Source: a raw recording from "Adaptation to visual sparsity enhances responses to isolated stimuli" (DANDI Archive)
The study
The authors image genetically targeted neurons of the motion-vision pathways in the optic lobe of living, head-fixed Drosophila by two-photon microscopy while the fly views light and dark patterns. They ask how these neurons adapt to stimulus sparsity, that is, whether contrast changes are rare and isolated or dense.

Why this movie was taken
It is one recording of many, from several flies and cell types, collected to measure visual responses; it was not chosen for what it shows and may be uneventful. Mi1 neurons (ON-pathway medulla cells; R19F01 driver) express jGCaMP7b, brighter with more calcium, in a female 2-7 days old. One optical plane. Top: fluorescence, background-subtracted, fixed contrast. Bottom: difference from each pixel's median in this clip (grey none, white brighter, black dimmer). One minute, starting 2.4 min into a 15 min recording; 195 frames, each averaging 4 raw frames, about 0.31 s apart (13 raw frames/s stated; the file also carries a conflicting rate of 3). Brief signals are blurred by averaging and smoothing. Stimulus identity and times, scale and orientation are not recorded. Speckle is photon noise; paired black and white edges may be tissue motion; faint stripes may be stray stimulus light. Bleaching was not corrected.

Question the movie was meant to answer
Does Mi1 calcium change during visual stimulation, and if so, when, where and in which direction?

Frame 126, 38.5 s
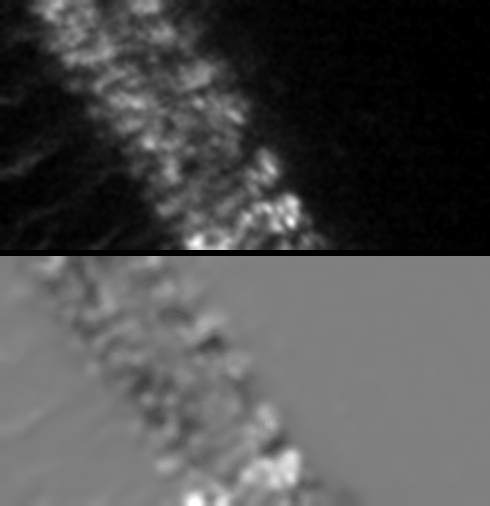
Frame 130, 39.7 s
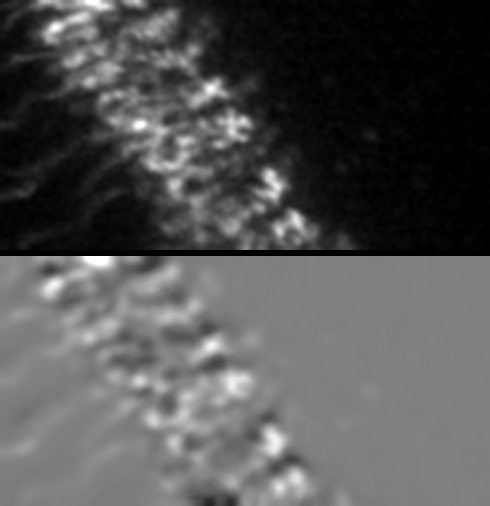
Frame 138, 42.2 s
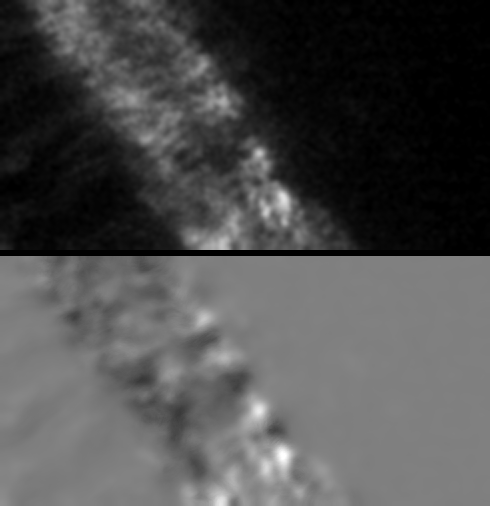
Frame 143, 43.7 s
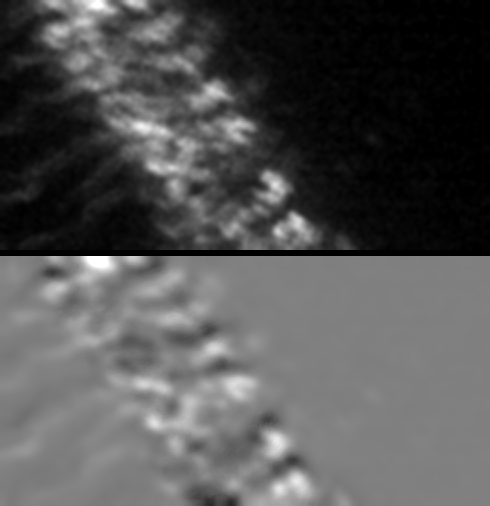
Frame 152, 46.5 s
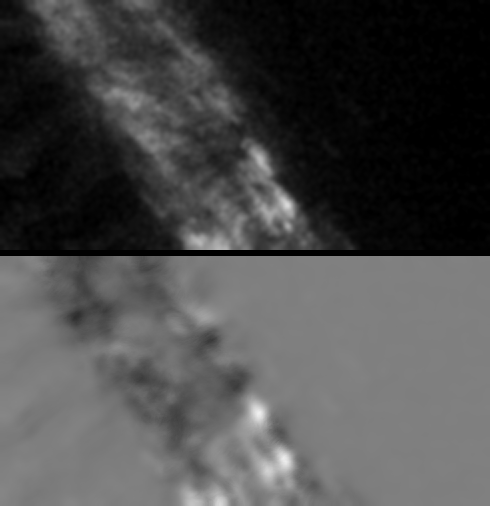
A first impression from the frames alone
Shared Mi1 brightenings fall on a roughly 4 s grid with one silent slot and extra off-grid rises. Seen: abrupt layer-wide rises at about 39.7, 43.7 and 47.7 s, with a smaller one at 35.4 s beforehand. The layer climbs again near 55.7-56.0 s and is high at 59.4-59.7 s, close to the same 4 s spacing. Near the intervening slot (about 51.7 s) the layer stays dim and smeared (51.1 and 52.6 s), while other rises fall off the grid (49.8, 53.2, 56.9 s). Inference: this would suit a stimulus with fixed time slots in which a light increment is sometimes omitted or replaced, as a sparse design might do. An internal or movement-linked rhythm is also possible. With so few events the grid could be chance.

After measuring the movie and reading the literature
Layer-wide brightenings seen; four-second timetable unproven
In one fly, a sheet of visual neurons brightened abruptly seven times in the last 25 s, but only four of the seven fit a 4-second timetable, all seven fell close to one phase of a 2-second tissue movement, and nothing here can say whether a stimulus caused them.

Mi1 cells repeat in every medulla column and brighten with light, so a full-field light change should lift the whole sheet together. The reader saw such lifts in the last 25 s and proposed a 4 s timetable with one silent slot.

What cannot be tested comes first: there is no stimulus log, structural channel or behaviour record, and only one of fifteen minutes. The cause is untested.

Seen: seven one-frame rises of 0.17-0.22 after 34 s. Three of seven (39.7, 43.7, 47.7 s) lift the imaged layer by 20-43%; four are weaker or patchy, and 56.9 s barely changes most strips. The slot near 51.7 s is indeed low.

The timetable is weak. At most four of the seven rises fit a 4.0 s grid (p=0.15). The reader's nine chosen times fit better (6 slots; 0 of 250 surrogates), but the period came from those times; with a free period p is 0.09 to 0.49. An autocorrelation peak at 4.0 s has p=0.03 in the selected window and is absent in 0-34 s. One low slot cannot show an omission.

The tissue rocks every 2.0-2.2 s. All seven rises lie near one phase, but 6 of 13 cycles give none. The same pose-to-pose transition elsewhere changes brightness by about zero on average for five of the seven rises; 43.7 and 47.7 s lack enough matches. One well-matched pair differs 1.33-fold across most pixels. Against this, direct pose-matched brightness is clearly higher for only three of seven, and axial movement that dims everything alike cannot be excluded. I infer some real calcium change (about 0.7), with motion adding to it.

Processing matters. Averaging four raw frames mixes poses within a frame and blurs onset by 0.3 s; at eight raw frames, four of the seven remain prominent. Authors' alignment and per-frame background subtraction could alter small steps. A one-minute excerpt with few events makes a chance grid easy.

None of five other movies shows the grid, and overlapping 809 does not match (r=0.02), though stimulus order may differ. A 2.0 s rhythm in two of two first-minute Mi1 movies shows the measure can find a clock.

The record names sparse and dense stimuli but no timing; the full paper was not found. The nearest opened paper, PMC13211874, already shows Mi1 transients to full-field light. Nothing new is established. The stimulus log and full recording would decide.

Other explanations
1. Visual stimulus with 4 s or 2 s slots, one omitted. FOR: 2.0 s regular rhythm in 2 first-minute Mi1 movies looks like a stimulus clock (inferred); 39.7, 43.7, 47.7 and 49.8 s fit 2 s multiples. AGAINST: 53.2 and 56.9 s do not; 4 of 7 rises on a 4 s grid is p=0.15; no match with 809; one low slot (51.7 s) cannot establish an omission. About 0.2. An irregular (sparse or random) stimulus without slots is compatible with the best explanation.
2. Motion or focus artefact. FOR: 7 of 7 rises near a motion trough, phase R=0.90 for six, smeared frames, dark-zone light also follows the motion rhythm and correlates with the layer (r=0.43). AGAINST: 6 of 13 troughs give no rise; matched transitions average about zero for 5 of 7; pose predicts at most 14% of late brightness out of sample. About 0.25 as the main cause; likely adds to several.
3. Movement- or arousal-linked real calcium. FOR: phase sharing. AGAINST: no locking in 0-34 s (R 0.08-0.20), inconsistent in 943. About 0.15, overlapping with the best explanation.
4. Stray stimulus light: dark zone 0.0019-0.0046 against layer 0.277; about 0.02, though background was subtracted before we saw it.
5. Bleaching or saturation: 0.02% saturated pixels and a non-monotonic slow level do not give abrupt rises.

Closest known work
Nearest opened: PMC13211874 (passages). Same: two-photon calcium imaging of Mi1, transient rise to full-field light that decays to a plateau. Differs: GCaMP6f, known 5 s on and 5 s off flashes, averaged; no omitted slot. Left as new here: nothing established; only an untested timetable.
PMC9651947 (opened passages): shared gain across visual projection neurons, negatively and weakly related to walking; a red structural channel excluded brain motion. Differs: other cells, behaviour recorded.
PMC8846588 (opened passages): proboscis glued to reduce head motion; no 2 s rhythm described there.
PMC8371135 (not opened, abstract): OFF-pathway inputs including Tm2; not about timing.

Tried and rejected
Sharpness as cause: r=-0.20. Nearest-neighbour and ridge pose correction: low predictive power (6-10% whole clip; late 1% and 14%; early 11% and -10%), so it cannot clean the trace. Recording-clock alignment to 809 and 943: no lag-0 match; r of 0.37-0.41 at other lags is within lag-search spread (sd 0.17-0.18). Rayleigh on ten rises over the whole clip: p=0.11. Phase locking to a second motion component (six rises R=0.83, p=0.007-0.012) goes towards motion; 47.7 s is at a different phase there. Consecutive pose-matched frames share bright or dim state (r=0.35, 53 overlapping pairs): weak, not independent.

